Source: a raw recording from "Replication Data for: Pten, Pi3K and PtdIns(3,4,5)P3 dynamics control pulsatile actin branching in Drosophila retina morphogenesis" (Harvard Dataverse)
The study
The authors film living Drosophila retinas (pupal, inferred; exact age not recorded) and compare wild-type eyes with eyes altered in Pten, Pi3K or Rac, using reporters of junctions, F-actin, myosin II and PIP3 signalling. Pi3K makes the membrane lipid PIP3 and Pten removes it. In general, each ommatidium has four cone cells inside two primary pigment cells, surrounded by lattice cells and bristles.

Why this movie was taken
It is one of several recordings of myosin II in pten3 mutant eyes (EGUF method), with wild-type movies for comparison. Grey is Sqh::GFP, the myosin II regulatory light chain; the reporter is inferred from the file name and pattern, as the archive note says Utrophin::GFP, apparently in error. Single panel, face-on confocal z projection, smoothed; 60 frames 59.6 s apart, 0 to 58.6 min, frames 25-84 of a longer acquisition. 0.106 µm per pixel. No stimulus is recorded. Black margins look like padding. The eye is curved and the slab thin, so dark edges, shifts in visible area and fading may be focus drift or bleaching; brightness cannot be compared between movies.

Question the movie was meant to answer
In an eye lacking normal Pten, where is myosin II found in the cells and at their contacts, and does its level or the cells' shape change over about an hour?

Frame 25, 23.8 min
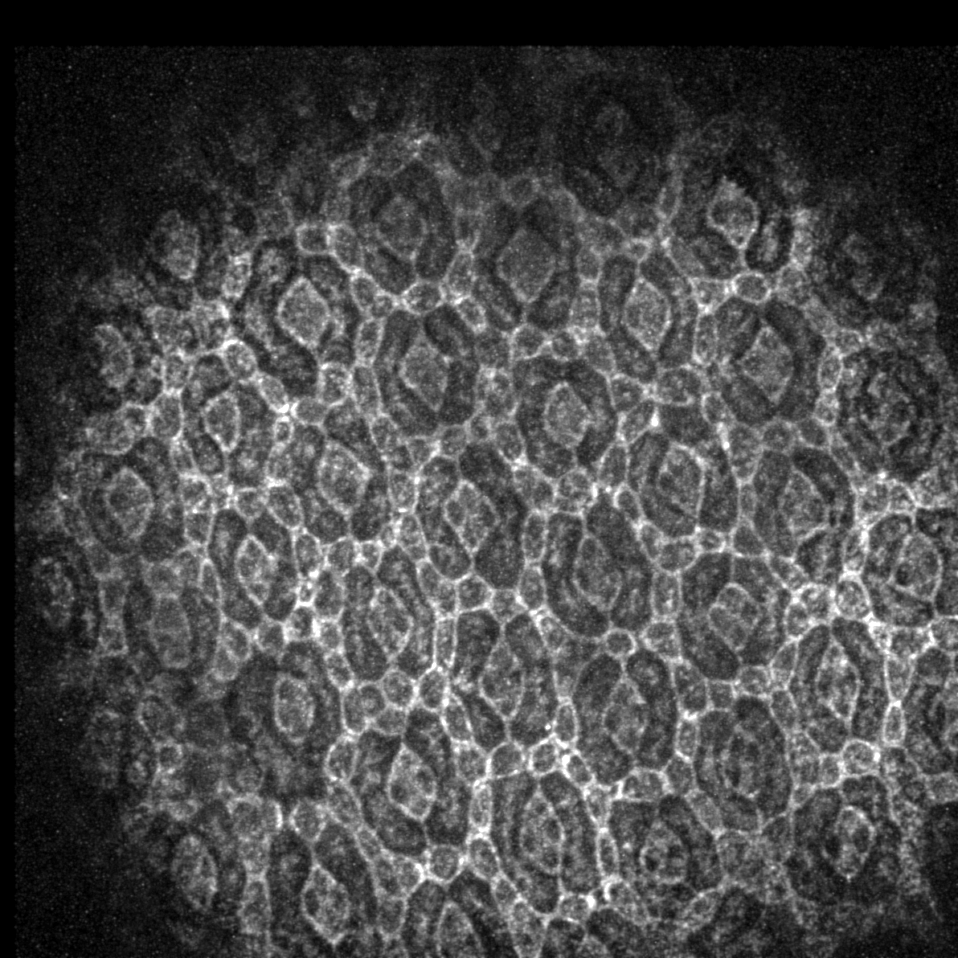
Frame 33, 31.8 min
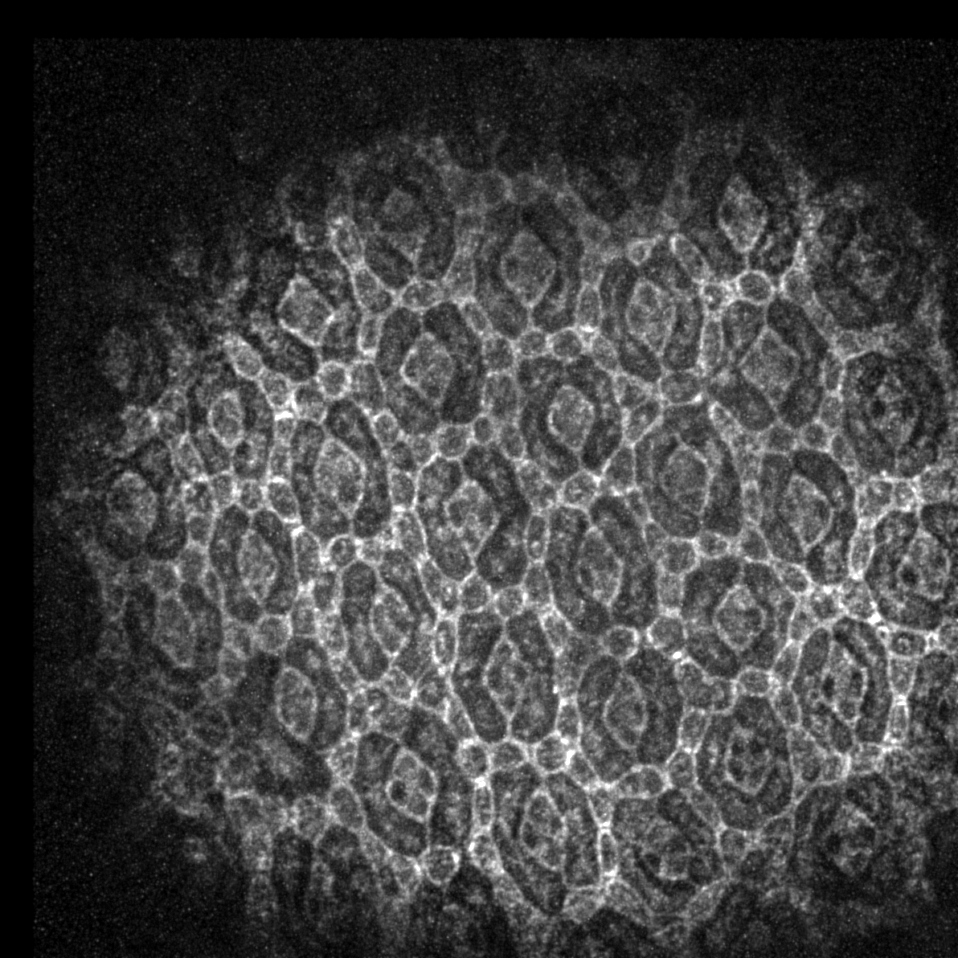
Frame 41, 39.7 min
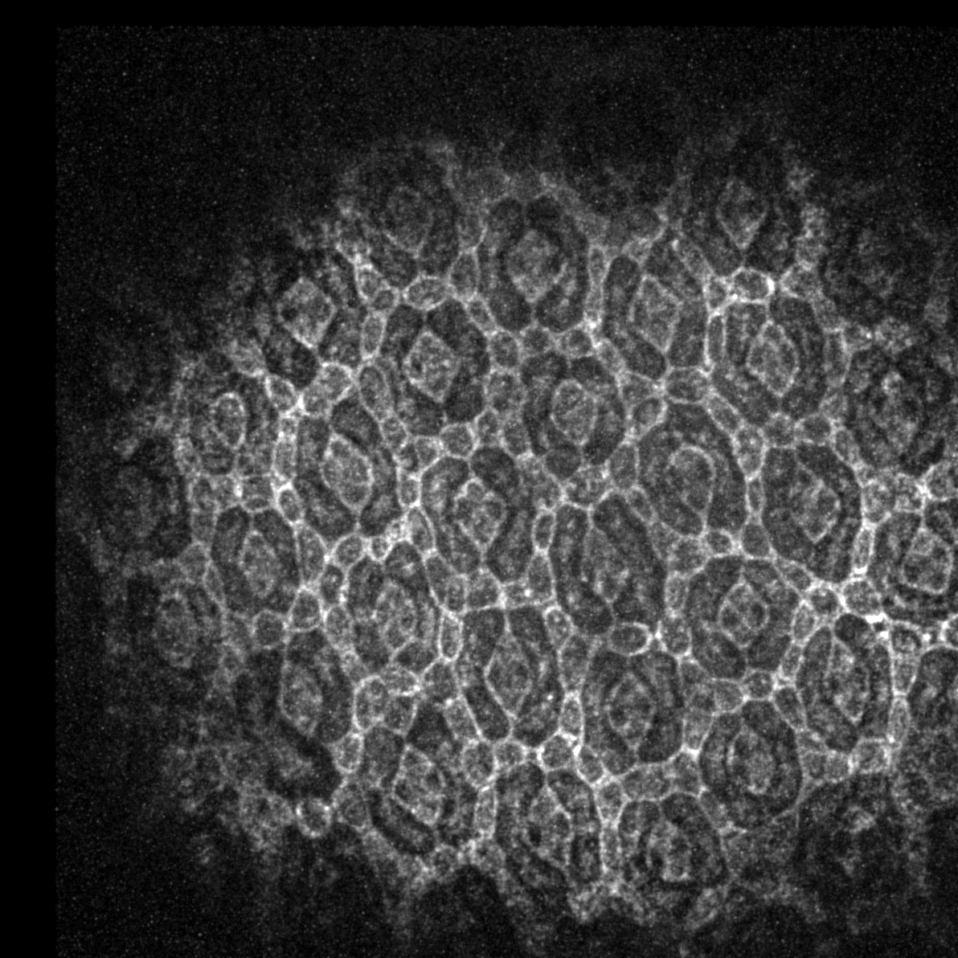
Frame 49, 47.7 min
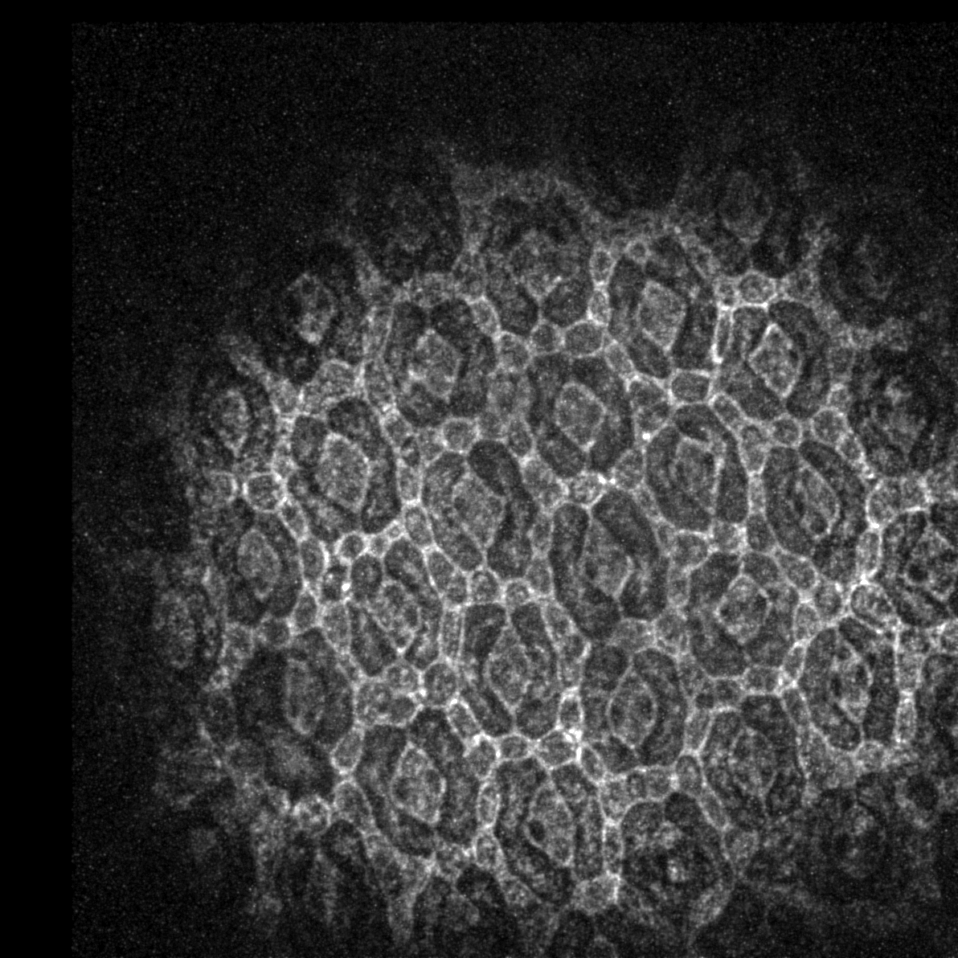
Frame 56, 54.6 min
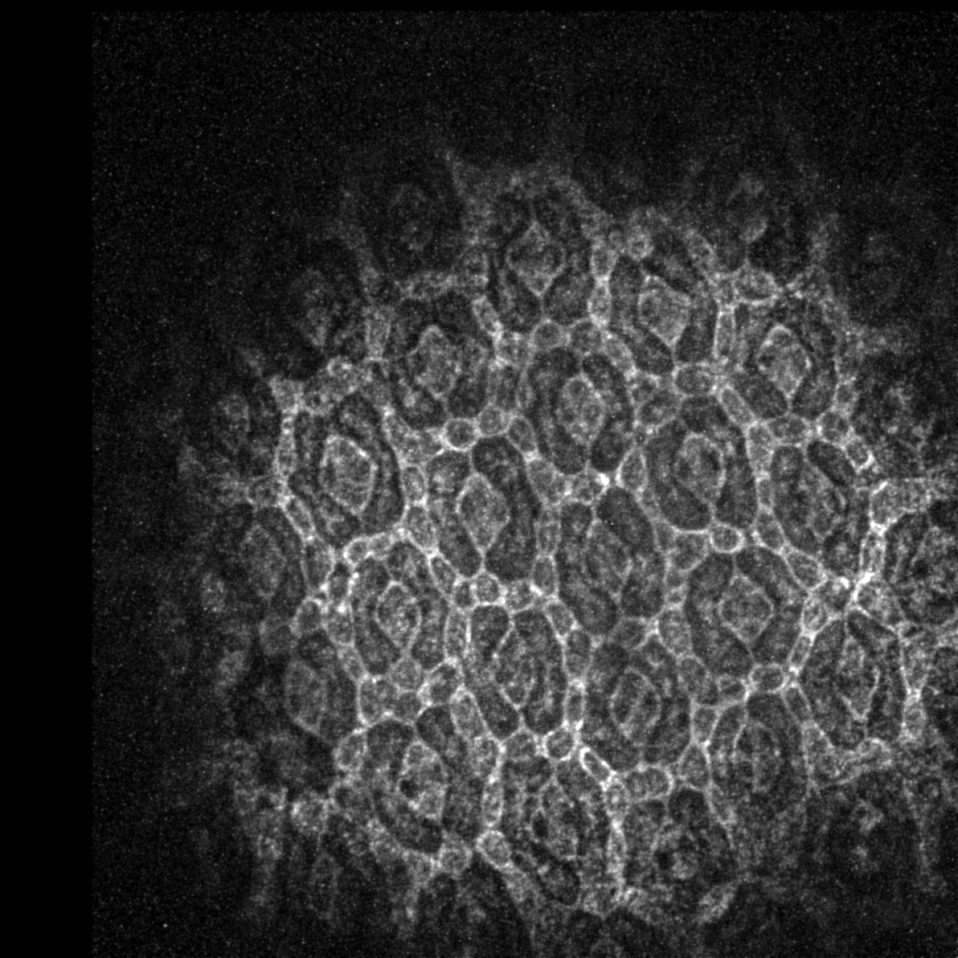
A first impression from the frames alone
Myosin-bounded compartments recur at the same primary-cell pole. Frames show a rounded, sparsely labelled compartment closed off by a myosin line at 27.8 min, a similar one near the same pole at 49.7 min, and a bordered compartment there again at 58.6 min, with more continuous primary apices between, for example at 54.6 min. At 27.8-29.8 min its interior looks darker than the rest of the primary apex, so it is cleared of myosin as well as bounded by it. Recurrence at a pole is informative because the two primary cells meet each other at the poles (established knowledge). Inference: either actomyosin bands nucleate repeatedly beside the primary-primary contact, or that contact swings to and fro so that one cell's end looks like a separate compartment. The second reading would make this contact remodelling and not a medial band.

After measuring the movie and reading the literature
Fleeting myosin lines cross an eye pigment cell
In one fly eye unit a line of the motor protein myosin closed off the end of a pigment cell in one frame, with weaker lines farther along the cell later, while the border between the two pigment cells stayed put; similar short-lived lines were picked up in normal eyes too.

What cannot be tested comes first. The movie has one reporter, one frame a minute and a projected stack. It cannot show what the lines are made of besides myosin, what forms them, or how they rise and fall.

The first reader saw a myosin-bounded compartment at one primary-cell pole at 27.8, 49.7 and 58.6 min, and proposed bands forming beside the primary-primary contact, or that contact swinging. The best-matching ommatidium lies near mid-field, not beside the fading margin, so the match is my inference. One of the three compartments is clear: at 27.8 min the lower end of the right primary cell is closed off by a line. At 49.7 min a marginal line lies at the waist instead, and at 58.6 min there is only a weak bridge that the line detector misses. The enclosed region is darker than its cell, but the continuous frame at 54.6 min is almost as dark, so the interior is not specially cleared.

The swinging contact is poorly supported. The contact is detected in 59 of 60 frames and stays within 84-97 degrees, while the bands lie 5.7 and 8.4 um along the cell.

Recurrence beside the contact is weak too. Full-width lines pass threshold at this pole in 14 of 60 frames (4 when shuffled). That is the highest of 21 well-traced sectors here, but the opposite sector of the same ommatidium reaches 13, 32 of 137 well-traced wild-type sectors reach 14 or more, and the 14 frames are not clustered in time (P = 0.14). Lines are not enriched near contacts in this movie; in the four others there is a modest excess at 3-6 um and a deficit closer in. A longer life in pten3 disappeared after cleaning.

The ordinary reading is medial-apical myosin condensing briefly inside primary cells. PMC12848579, the nearest paper opened, states this from earlier work and describes fibres across the cell width and tufts at its dorsal and ventral ends. What remains new is one clear full-width closure at a pole. Even this reading is inferred: 5 of 22 lines persist to the next frame in the target, barely above background, and the shuffle does not imitate a random mesh.

Processing could contribute. The z projection can merge strands from different heights into one line, smoothing can join spots, and the 60-frame excerpt hides earlier behaviour. Time averaging was not applied to single frames. The source paper and Blackie 2020 could not be read. This is a modest example of known behaviour.

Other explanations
1. Primary-primary contact swings (reader's second reading). Against: 59/60 frames within 84.3-96.7 deg; in every cited frame the contact is a separate line. About 3%.

2. Bands nucleate repeatedly beside the contact (reader's first reading). For: 14/60 frames, the only one of 21 well-traced sectors in this movie to reach 14; the other movies show a moderate excess at 3-6 um (up to 1.67 times). Against: the opposite upper-left sector of the same ommatidium reaches 13/60 (excluded from the 21 for static lines or tracing); bands are 5.7 and 8.4 um from the contact; no enrichment near contacts in this movie (0.97, 0.95, 1.10, 0.93, 1.18; n = 1020) and depletion within 3 um in the other four (0.35-0.72); 14 or more is common in wild type (32 of 137 sectors); no clustering in time (P = 0.14). About 7%.

3. Lattice cell overlapping in projection. Against: the primary outline is continuous in frames 28 and 30 and the neighbouring cells are visible outside it. About 3%.

4. Chance alignment of mesh texture, helped by the z projection, so that there is no band structure at all. Against: the closed ring at frame 29. For: frames 51 and 60 are weak, persistence is near background. About 17%.

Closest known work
NEAREST OPENED: PMC12848579 (passages; Development 2026). Same: states from earlier work that medial-apical actomyosin pulses in primary cells; primary-cell area oscillates; F-actin fibres from about 32 h span the cell width with Sqh along and between them; dorsal and ventral regions carry 'whisker-like' tufts. Differs: the passages read describe no single myosin line briefly closing off a pole, and no Pten. LEFT AS NEW: only the full-width closure at one pole, seen clearly once.

PMC5443664 (opened by passages): myosin II 1.8-fold higher at primary-primary than at cone-cone contacts; fits the steady pole line, not the bands.

PMC7353141 (Blackie 2020): not in the open collection, known only through PMC12848579; probably closer. PMC10737437 (Rosa-Birriel 2024) and PMC8908789 (Malin 2022): not in the open collection.

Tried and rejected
- Along-cell kymograph and peak count: peaks in nearly every frame, not specific.
- First midline hugged the cone-cell edge; moved outward and repeated.
- Positive control: the target's two pole contacts are detected as near-continuous lines (lower one 59/60 frames).
- Target pole as unusually recurrent: 14/60 is highest of 21 well-traced sectors from 8 ommatidia here, but 16 of all 80 sectors (including badly traced ones) and 32 of 137 well-traced wild-type sectors reach 14. Rejected.
- Clustering of events in time at that pole: P = 0.14. Not shown.
- Longer-lived bands in pten3: raw persistence 0.29-0.32 against 0.12-0.16; cleaned, 0.107, 0.137, 0.119 against 0.117, 0.092. Rejected.
- More bands in pten3: 0.45-0.62 against 0.69-0.92 in wild type, wrong direction and not comparable between movies.
- Cleared interior specific to banded frames: frames 55 and 56 are as dark as frame 29. Rejected.
- Marginal ommatidium as target: poorer fit.
- Could not run: junction marker, F-actin, sub-minute filming, unprojected stack, isotropic-mesh null.

